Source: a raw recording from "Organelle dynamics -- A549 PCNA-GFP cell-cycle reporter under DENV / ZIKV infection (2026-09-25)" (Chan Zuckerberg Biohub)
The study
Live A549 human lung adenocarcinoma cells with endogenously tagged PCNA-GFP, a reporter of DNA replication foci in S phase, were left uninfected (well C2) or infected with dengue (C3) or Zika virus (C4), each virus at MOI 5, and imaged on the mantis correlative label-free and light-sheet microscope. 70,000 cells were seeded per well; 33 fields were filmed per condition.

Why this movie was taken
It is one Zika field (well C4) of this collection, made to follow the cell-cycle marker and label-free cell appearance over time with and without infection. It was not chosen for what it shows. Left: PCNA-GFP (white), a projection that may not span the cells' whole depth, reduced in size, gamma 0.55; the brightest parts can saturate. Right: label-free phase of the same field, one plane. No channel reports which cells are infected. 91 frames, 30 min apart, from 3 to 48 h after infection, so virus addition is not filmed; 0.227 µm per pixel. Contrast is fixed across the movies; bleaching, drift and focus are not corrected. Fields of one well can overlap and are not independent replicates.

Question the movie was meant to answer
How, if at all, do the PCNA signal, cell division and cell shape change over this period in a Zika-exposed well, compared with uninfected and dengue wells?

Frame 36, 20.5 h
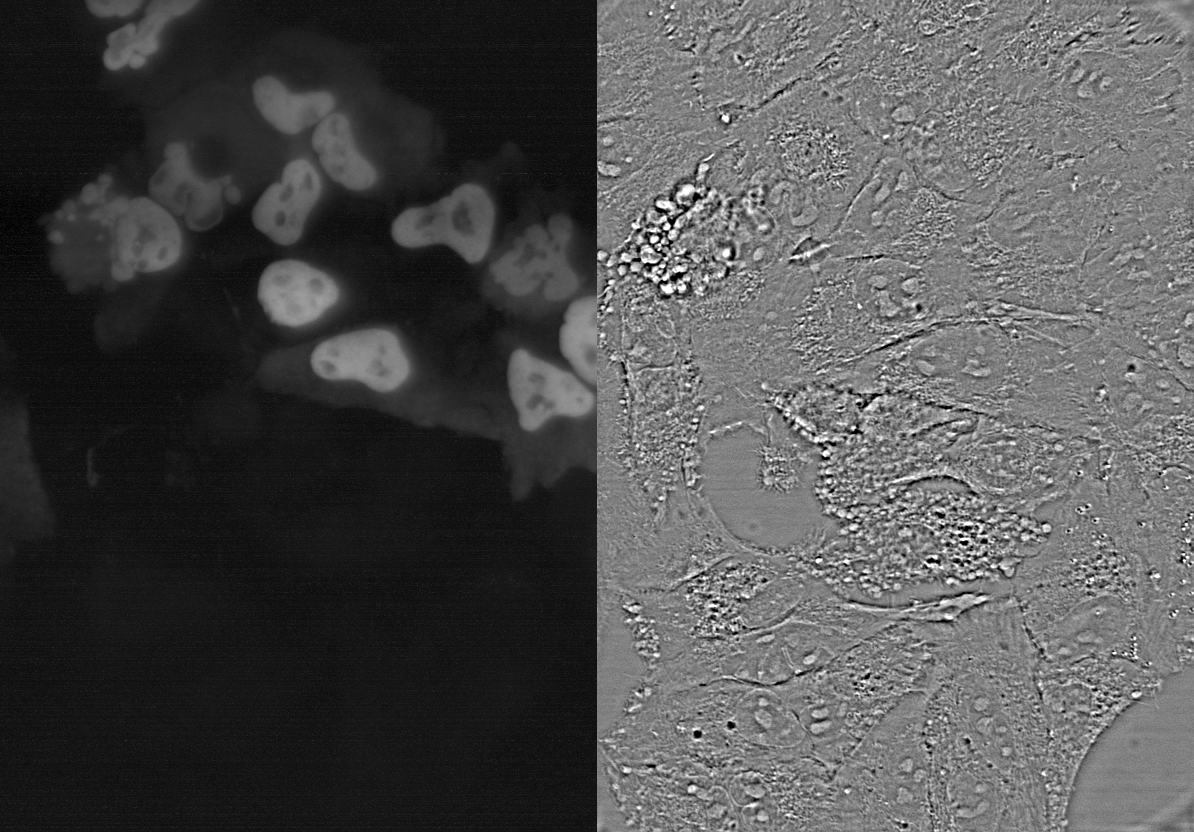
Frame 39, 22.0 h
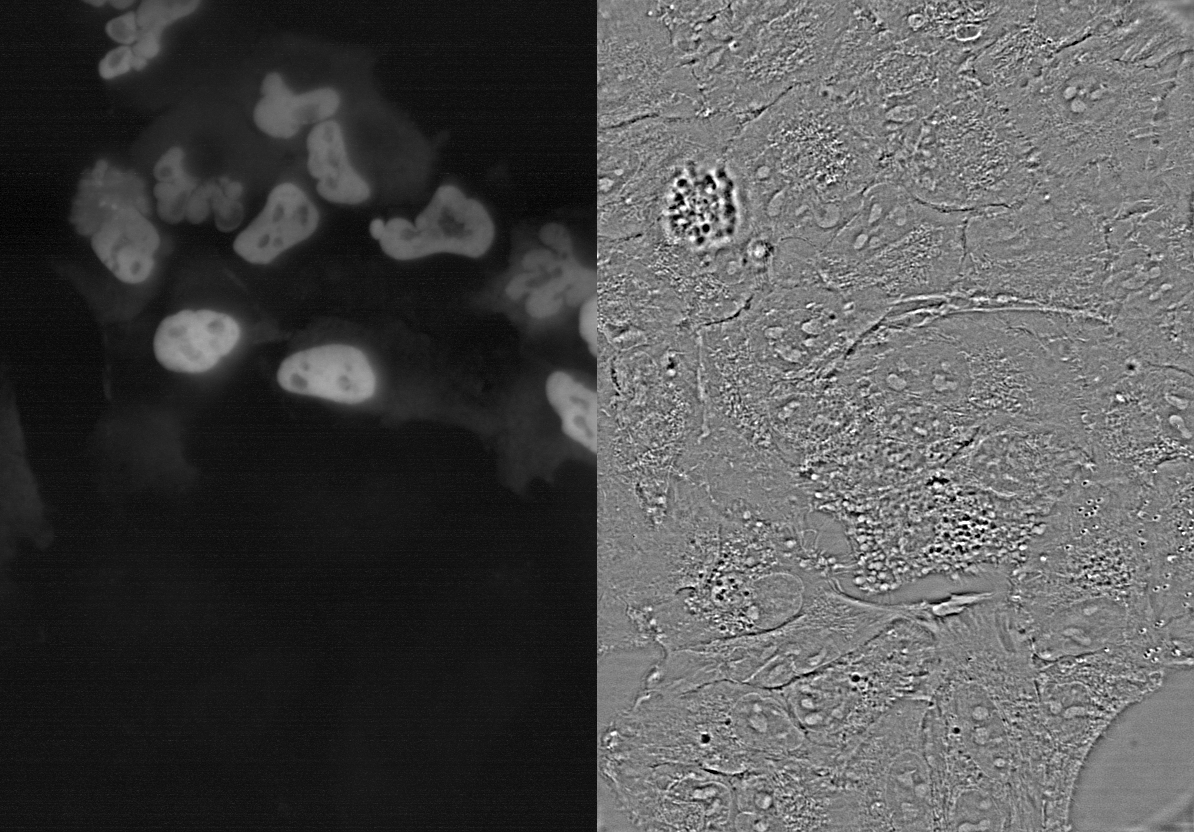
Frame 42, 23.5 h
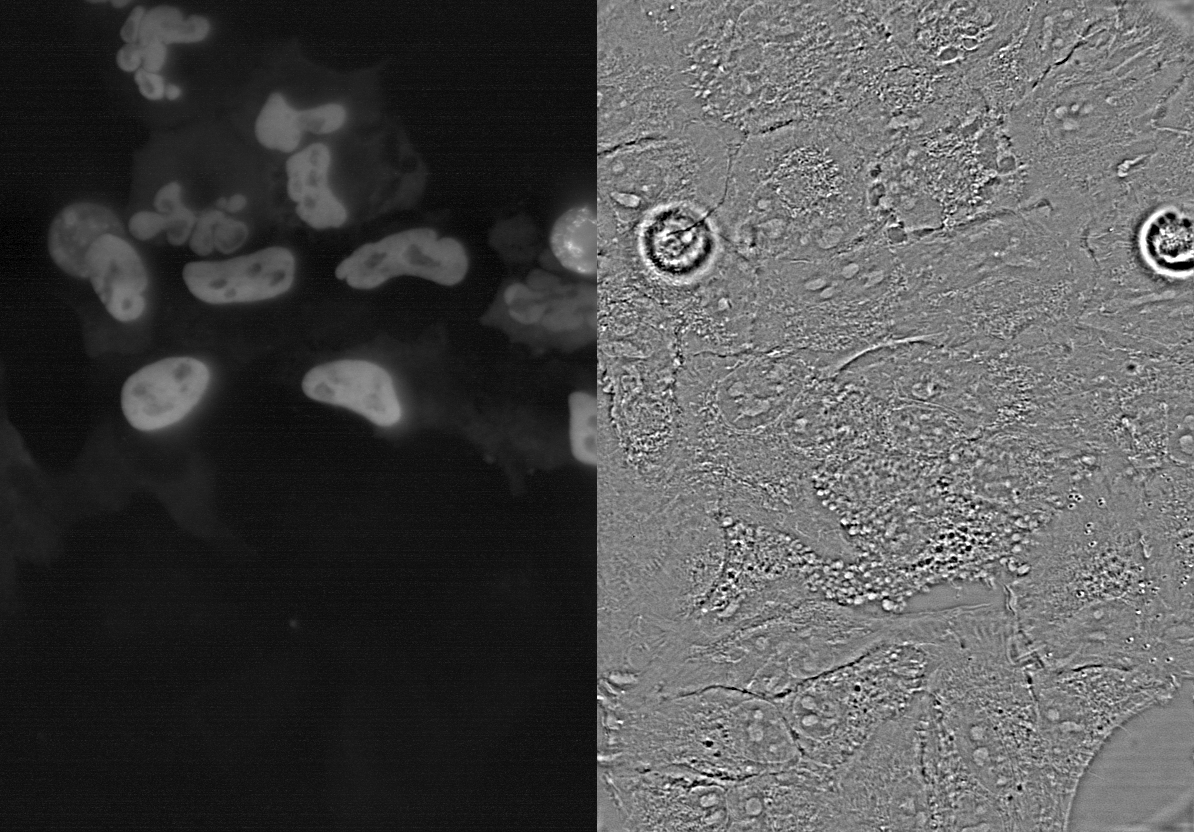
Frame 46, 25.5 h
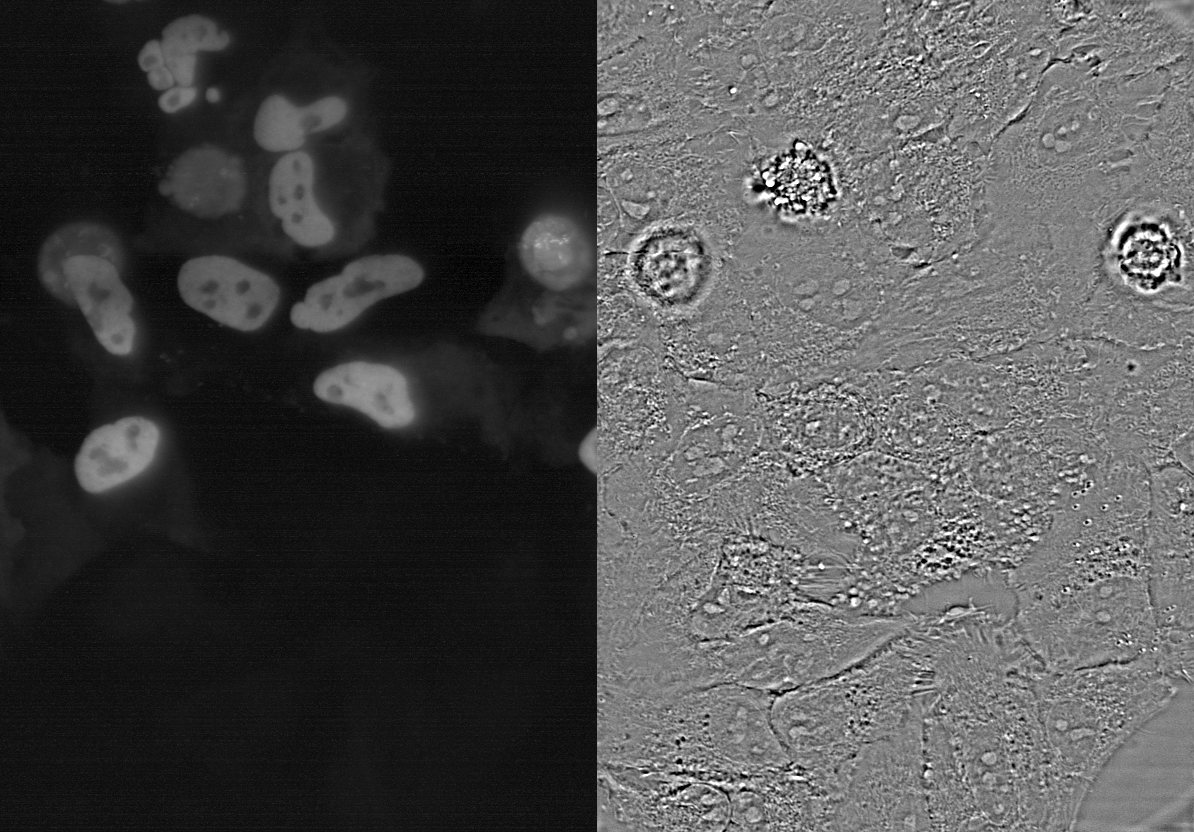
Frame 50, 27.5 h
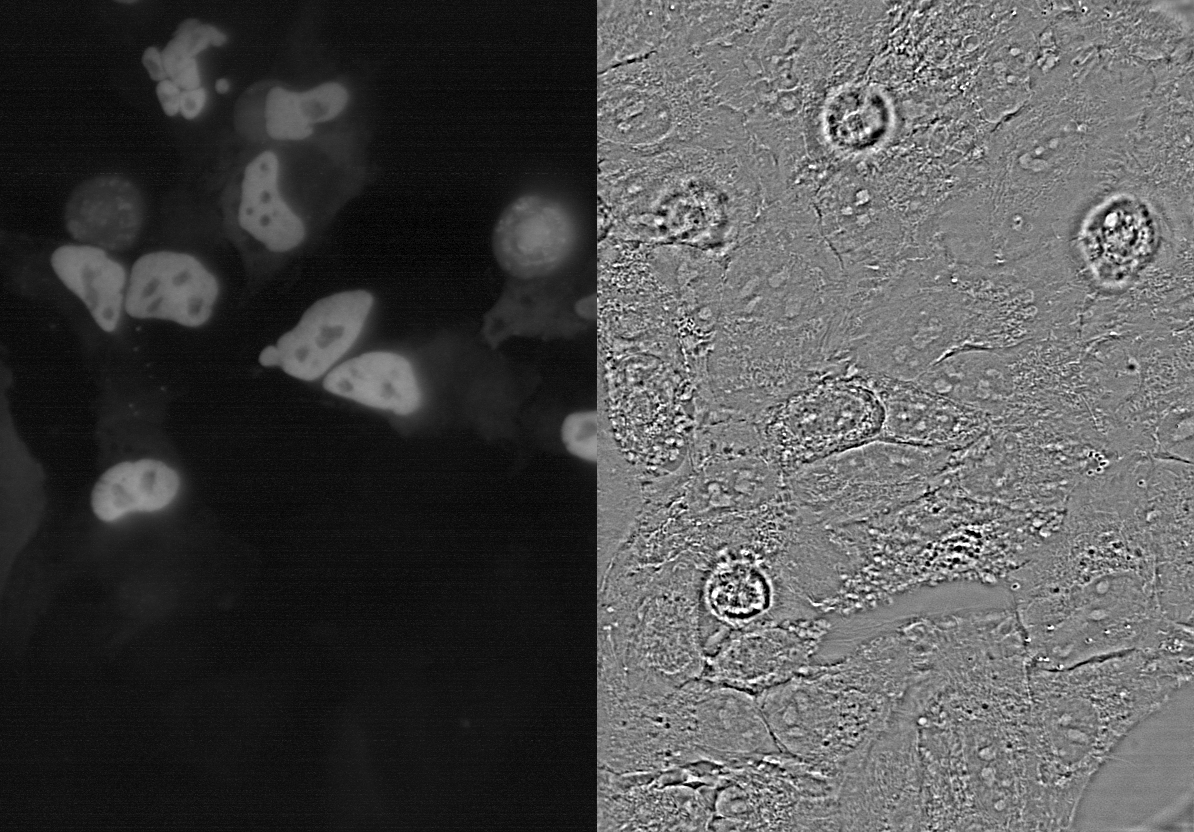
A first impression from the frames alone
A rounded PCNA-excluding zone sits against an indented nucleus for hours before the cell dies. Seen: the nucleus of the upper central cell becomes crescent-shaped and faces a rounded area with less PCNA than the surrounding cytoplasm. The area is visible at 24.5-33.0 h with a brighter rim of cytoplasm beyond it. The nucleus fragments by 33.5 h. Earlier, the left-centre nucleus curves around a similar dark zone and that cell dies by 25.0 h. Known: flaviviruses collect rearranged ER into perinuclear replication compartments that can indent the nucleus. Inference: a dense membrane compartment would exclude soluble PCNA-GFP, so the reporter could give an indirect negative image of viral factories. A large Golgi or centrosomal region, a single vacuole, or an overlying PCNA-poor cell are alternatives.

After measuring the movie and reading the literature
PCNA-poor pocket beside the nucleus precedes death
In four cells from the Zika-exposed well, a rounded patch beside the nucleus held only about 40-74% of the tagged protein signal of the surrounding cytoplasm for hours; this could be the virus's known membrane factory, but two dengue-well cells and one uninfected cell had similar or weaker patches and nothing filmed identifies what the patch is.

The test that would settle this, staining for viral protein, ER and Golgi, cannot be done on these movies, and a blinded per-cell frequency was not obtained. What follows is therefore a confirmed sight with an unproved meaning.

Both cells named by the first reader have a rounded PCNA-poor pocket beside the nucleus. In the upper central cell it is followed from 23.5 to 33.0 h, with a weaker form from about 21.5 h. Its intensity moves from about 0.7 of the surrounding rim to 0.54-0.59, over roughly 66-149 µm2. The nucleus looks bean-shaped against it and has fragmented at 33.5 h. The left-centre cell has a smaller, deeper pocket (0.39-0.57) from 19.5 to 24 h, within granular phase texture, before it rounds up. Indentation is judged by eye; its measurement failed.

The pocket outlasts transient peripheral vacuoles and a passing floating cell. The bright rim lies farther from the nucleus, so simple thickness is unlikely. An incomplete projection depth cannot be excluded without the z stack.

Across six movies, clear pockets occur in 4 Zika-well cells in 3 fields, 2 dengue sister cells in 1 field and 1 uninfected cell in 1 of 2 fields. A fifth Zika cell was withdrawn because its dark disc may be its own nucleus. The Zika minima (0.39-0.54) are deeper than the mock cell's (0.65), and the upper central cell's pocket lasts longer than the mock's 4 h. But the mock pocket is as large and overlaps most earlier frames of the upper central cell; dengue pockets are mostly no deeper than the mock. One unverified mock point gave 0.48. Texture was rougher inside the pocket in one cell only. Eligible cells were not counted, fields may overlap, and automated counts were contaminated. The first reader's refutation test is therefore partly met.

Known work makes a viral compartment plausible: one-sided clusters of Zika replication vesicles in most infected A549 cells (the nearest paper), live ER compartments of 50-300 µm2, and an ER toroid beside the nucleus. I infer crowded membrane enlarged by virus at about 50%, and an ordinary centrosome/Golgi/ER region at about 35%. No link to death is shown: most tagged cells in these infected fields die, and clustering is reported to delay death. The record describes none of this. What may be new is only the live negative image by a soluble replication reporter.

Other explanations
1) Ordinary centrosome/Golgi/ER-rich region, visible because cytoplasmic PCNA-GFP is bright after division, no viral contribution: about 35%. For: the mock cell, and sister-cell zones in dengue that fade like it. Against: Zika minima are deeper and A lasts longer, but with 4 cells against 1 this is not a statistical difference. Of 12 hand-placed points in other mock cells, 11 gave no enclosed dip; one (0354 f31) gave 0.48, fully enclosed, with an abrupt edge, and was not verified as cytoplasm, so it remains a possible counterexample. 2) Stress or misfolded-protein aggresome, not specifically a viral factory: about 8%; reported in ZIKV-infected A549, so it overlaps with the best guess. 3) Fluid vacuole: about 3%. Cell A forms vacuoles, but these are darker, multiple and resolve within about 2-3 h while the zone persists. 4) Overlying PCNA-poor cell, cell thickness, or incomplete projection depth: about 4%. No second nucleus or outline was seen in phase; the rim is farther from the nucleus, where cells are usually thinner; depth cannot be checked.

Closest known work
Nearest: PMC13288479 (passages opened). Same cell line and virus: replication vesicles and modified ER cluster on one side of the nucleus at the MTOC within a vimentin cage. Differs: the passages read are fixed immunofluorescence, with no soluble-reporter exclusion and no tracking to death; it says clustering delays death pathways. PMC10754076 (passages opened): live ER imaging of ZIKV compartments of 50-300 µm2, a positive image; area resembled that of uninfected perinuclear regions, and ER density distinguished infection. PMC13517270 (passages opened): ZIKV makes an ER toroid beside the nucleus; NS3 alone suffices; other cell lines. PMC8435300 (passages opened): EM of large ZIKV factories with mitochondria around them; glioblastoma. PMC9640912 (passages opened): live rise of perinuclear ER signal in DENV infection. PMC7381349 (passages opened): organelle changes in ZIKV infection; no such zone in the passages read. PMC11647624 and PMC2593798 (not opened; abstracts): vimentin at nuclear concavities and huntingtin aggregates indenting nuclei, without virus. Left as new: only the possible live negative image by a soluble replication reporter, followed over hours in single cells.

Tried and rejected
Cell D in field 0330 (f41-53, ratio 0.46-0.57) was counted in the first draft and is now withdrawn: at f41-43 no direction from its dark disc meets a bright nucleus, so the disc may be the PCNA-poor nucleus itself after an abnormal division. Flood-fill basins also detect nucleoli and gaps and miss A after f42; counts not used. The first ray scan printed nothing. Its repeat gave zone/cytoplasm 0.017, 0.020, 0.014 (Zika), 0.010 (dengue), 0.010 and 0.007 (mock), but the montage shows many gaps or vacuoles, so it is not evidence. Edge width (1.4-5.4 µm infected, 1.8-7.7 µm mock cell) did not separate conditions. Phase-texture SD did not support a common granular zone. Nuclear solidity failed through merging. Time-to-death prediction, blinded per-cell frequency and mock/infected comparison in more fields were not done.

